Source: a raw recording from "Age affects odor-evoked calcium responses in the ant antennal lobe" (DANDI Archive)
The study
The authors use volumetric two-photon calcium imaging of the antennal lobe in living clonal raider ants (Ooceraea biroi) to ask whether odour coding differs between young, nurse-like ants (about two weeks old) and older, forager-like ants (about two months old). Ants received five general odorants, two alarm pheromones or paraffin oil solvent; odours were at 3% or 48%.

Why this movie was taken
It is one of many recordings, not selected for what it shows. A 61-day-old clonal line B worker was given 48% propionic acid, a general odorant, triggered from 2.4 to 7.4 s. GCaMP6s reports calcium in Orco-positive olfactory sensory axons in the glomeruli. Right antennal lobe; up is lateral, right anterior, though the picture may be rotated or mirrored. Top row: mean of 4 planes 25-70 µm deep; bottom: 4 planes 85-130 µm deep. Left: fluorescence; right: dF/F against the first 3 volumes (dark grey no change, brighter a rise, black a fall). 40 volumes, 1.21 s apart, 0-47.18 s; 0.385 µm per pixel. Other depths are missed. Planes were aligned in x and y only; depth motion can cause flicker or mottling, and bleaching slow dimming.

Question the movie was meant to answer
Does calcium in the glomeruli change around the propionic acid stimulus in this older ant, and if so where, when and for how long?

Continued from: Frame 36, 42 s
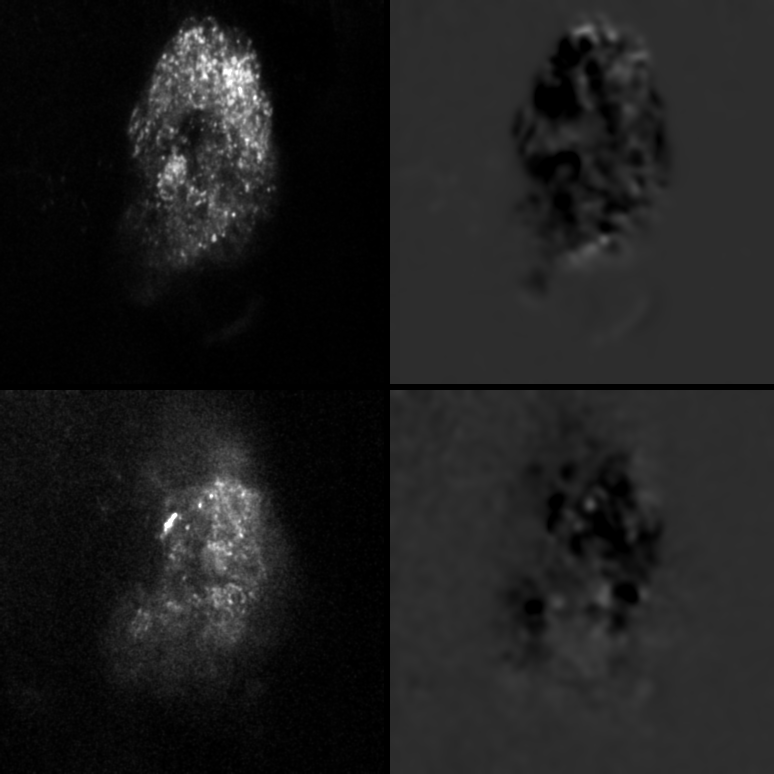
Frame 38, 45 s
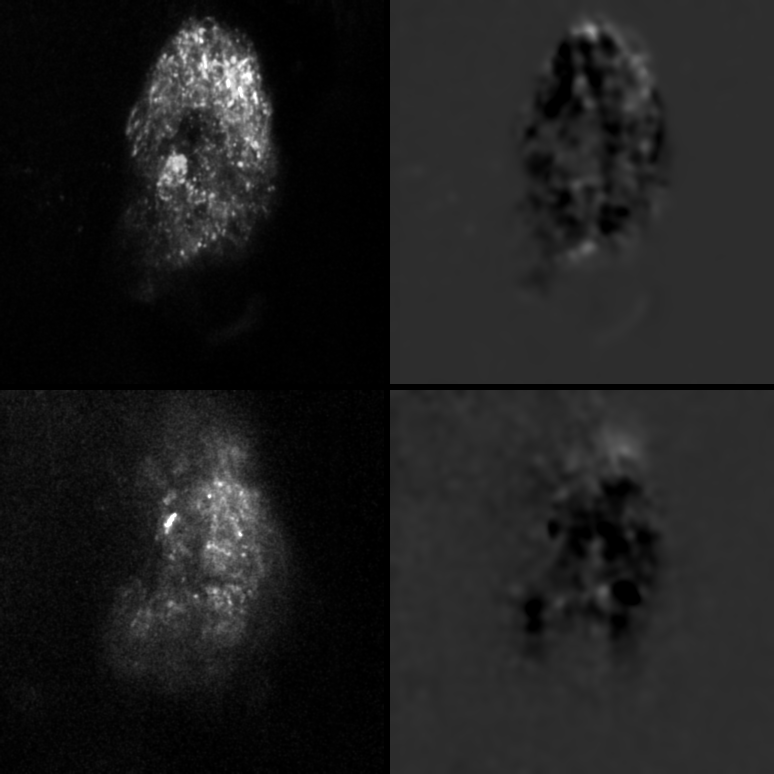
The lobe continues to shift in depth about 36 to 37 s after the trigger ended, and its sensory axons still show no convincing late response. In the shallow neuropil, the compact cluster brightens again over both volumes and its dark crescent disappears, while terminals near the opposite margin lose brightness and leave a new dark patch. Renewed firing could brighten the cluster, but this exchange between regions is the one that accompanied earlier shifts.

In the deep lobe, the spot beside the ring-shaped glomerulus recovers slightly at 43.5 s, then fades as the dark patch over the ring enlarges. The fine puncta in the central dimmed area vanish by 44.7 s, supporting axon swellings passing through focus. At the same time, the diffuse rise beyond the probably lateral end returns, where it also appeared at 24 to 30 s and where hazy fluorescence already lay. Calcium entry into axons there is possible, but it lacks a glomerular outline and more likely reflects labelled tissue shifting toward these planes.

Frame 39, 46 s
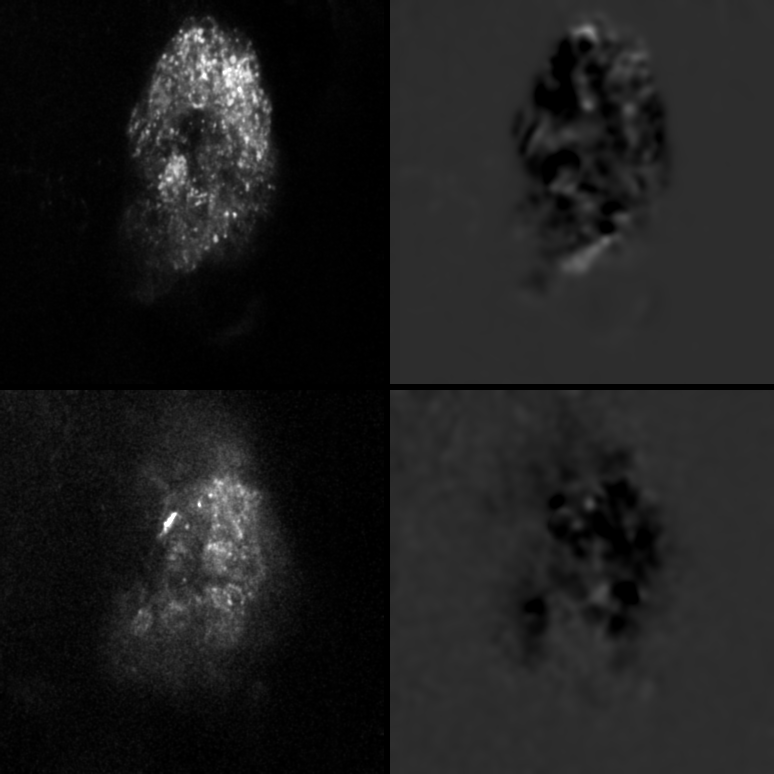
The lobe slips in depth once more, about 38 s after the trigger ended, and its sensory axons again show no convincing response. In the shallow neuropil, the compact cluster turns dimmer and grainier and its dark crescent returns, while sharp puncta and a wedge-shaped rise appear along the margin opposite the probably lateral end. This is the exchange seen at 42.3 s, now reversed twice in under 4 s without odour. Firing could brighten that margin, but a wedge following the tissue edge better fits the lobe's boundary moving across it.

In the deep lobe, the diffuse rise beyond the probably lateral end vanishes within one volume, faster than GCaMP6s usually decays, supporting passing tissue. The spot beside the ring-shaped glomerulus is almost back to baseline, while the ring keeps its dim centre and lies about 30% below its baseline brightness. Its dark patch may therefore reflect a different section through that glomerulus, or gradual bleaching, rather than inhibition.

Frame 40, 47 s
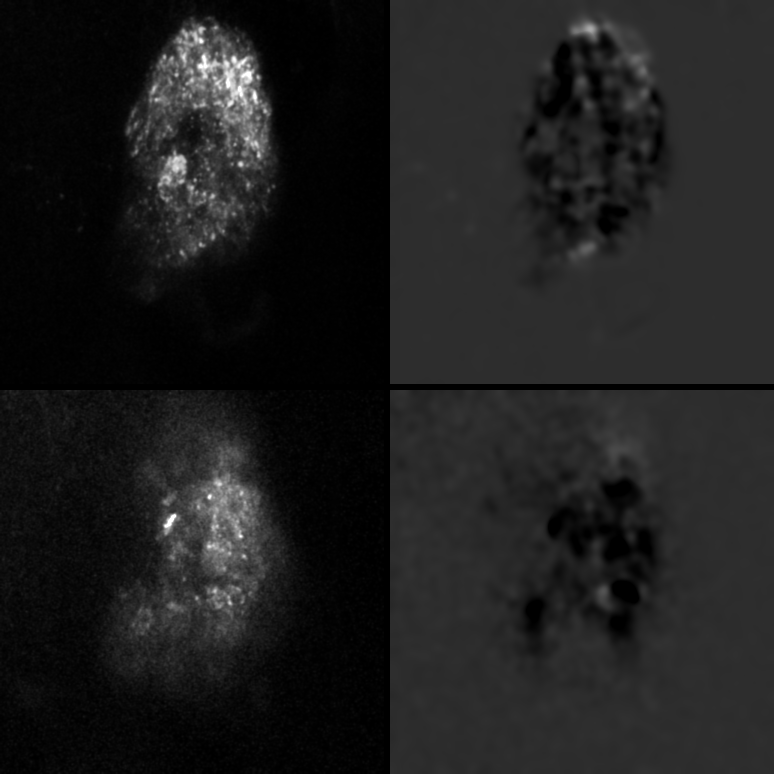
The lobe slips back toward its 44.7 s position as the recording ends, about 40 s after the trigger ended, and its sensory axons give no convincing sign of a late odour response. In the shallow neuropil the compact cluster becomes bright again and its dark crescent disappears, while the wedge along the opposite margin shrinks to a small spot and the dark patch beside it enlarges. In the deep lobe, a faint rise returns beyond the probably lateral end, and small rises flank the dark patch over the ring-shaped glomerulus. Firing could brighten the cluster, but these linked changes again fit movement.

Over the whole trial, no glomerulus shows a calcium rise clearly tied to propionic acid. The early deep brightening beside the ring remains unproven: it was larger at 20-29 s without odour, movement could hide a weak response, other depths were missed, and neurons that work without Orco are not reported.

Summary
Orco-positive sensory axons carry odour signals from the antenna to glomeruli, where spikes admit calcium into their terminals and GCaMP6s brightens. At rest (0-1.2 s) no glomerulus stood out, although a deep strip already swung by about 20%. The shallow terminals then held one displaced arrangement from 3.6 to 7.3 s, nearly the odour period. Within it, a deep group of puncta beside a ring-shaped glomerulus rose by up to 40% at 3.6-4.8 s and faded to 10% by 7.3 s. The same group rose again at 10.9-12.1 s, climbed to 55-70% at 20.6-29 s apart from a one-volume collapse at 26.6 s, and was nearly back to baseline by 44.7 s; the ring stayed in place and dimmed. A probably anterior spot appeared with new puncta at 9.7-10.9 s and faded by 26.6 s. From 8.5 s the shallow lobe dimmed by about 10%, most in a round area that reached nearly 40% below baseline, then levelled off, so bleaching is unlikely to be the main cause. In the shallow lobe, the compact cluster and the opposite margin changed in concert, most sharply at 41-47 s. Depth movement explains those linked changes well; for the deep group and the round area a calcium component cannot be excluded.

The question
The movie answers only partly. No glomerulus shows a calcium rise that is clearly tied to propionic acid and outlasts the resting flicker. The best candidate is the deep group at 3.6-6 s, within the stimulus, but it began as the tissue shifted and rose higher later without odour. In two other ants of 60 days given this odour, a broad deep region toward the end opposite the probably lateral one rose by about 25-45% at 3.6-8.5 s in one and mainly at 6 s in the other; what is probably the same region here stayed within resting flicker during the odour. Strong, widespread activation of the sampled terminals is therefore unlikely. A weak or brief response, one at missed depths, or one in Orco-independent neurons remains possible, and one trial cannot show an effect of age.

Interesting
1. One deep glomerulus, about 8 µm across, shows terminals around a dim centre through most of the trial, faintest at 26-29 s. Sensory axons may occupy an outer rind, leaving the core to other neurites. Confidence is fairly high for the ring and low for the rind. A fixed brain with Orco axons and projection neurons labelled separately would test it.

2. The lobe shifts repeatedly, and the shift at 3.6-7.3 s nearly matches the odour. In another propionic acid trial of this ant the lobe lurched at the trigger and at several later times; in an isopropanol trial it lurched only near 40 and 45 s. A behavioural reaction, airflow or chance could explain the match. Confidence is fairly high for movement, low for its cause. Filming the body and adding a calcium-insensitive label, with solvent trials, would separate these.

3. A shallow round area, about 15 µm across, begins dimming just after odour offset and recovers only partly. It could be a glomerulus whose resting calcium falls, or terminals leaving the imaged depth. Confidence is high for the dimming, low for its cause. The same calcium-insensitive label, with repeated odour and solvent trials, would distinguish them.

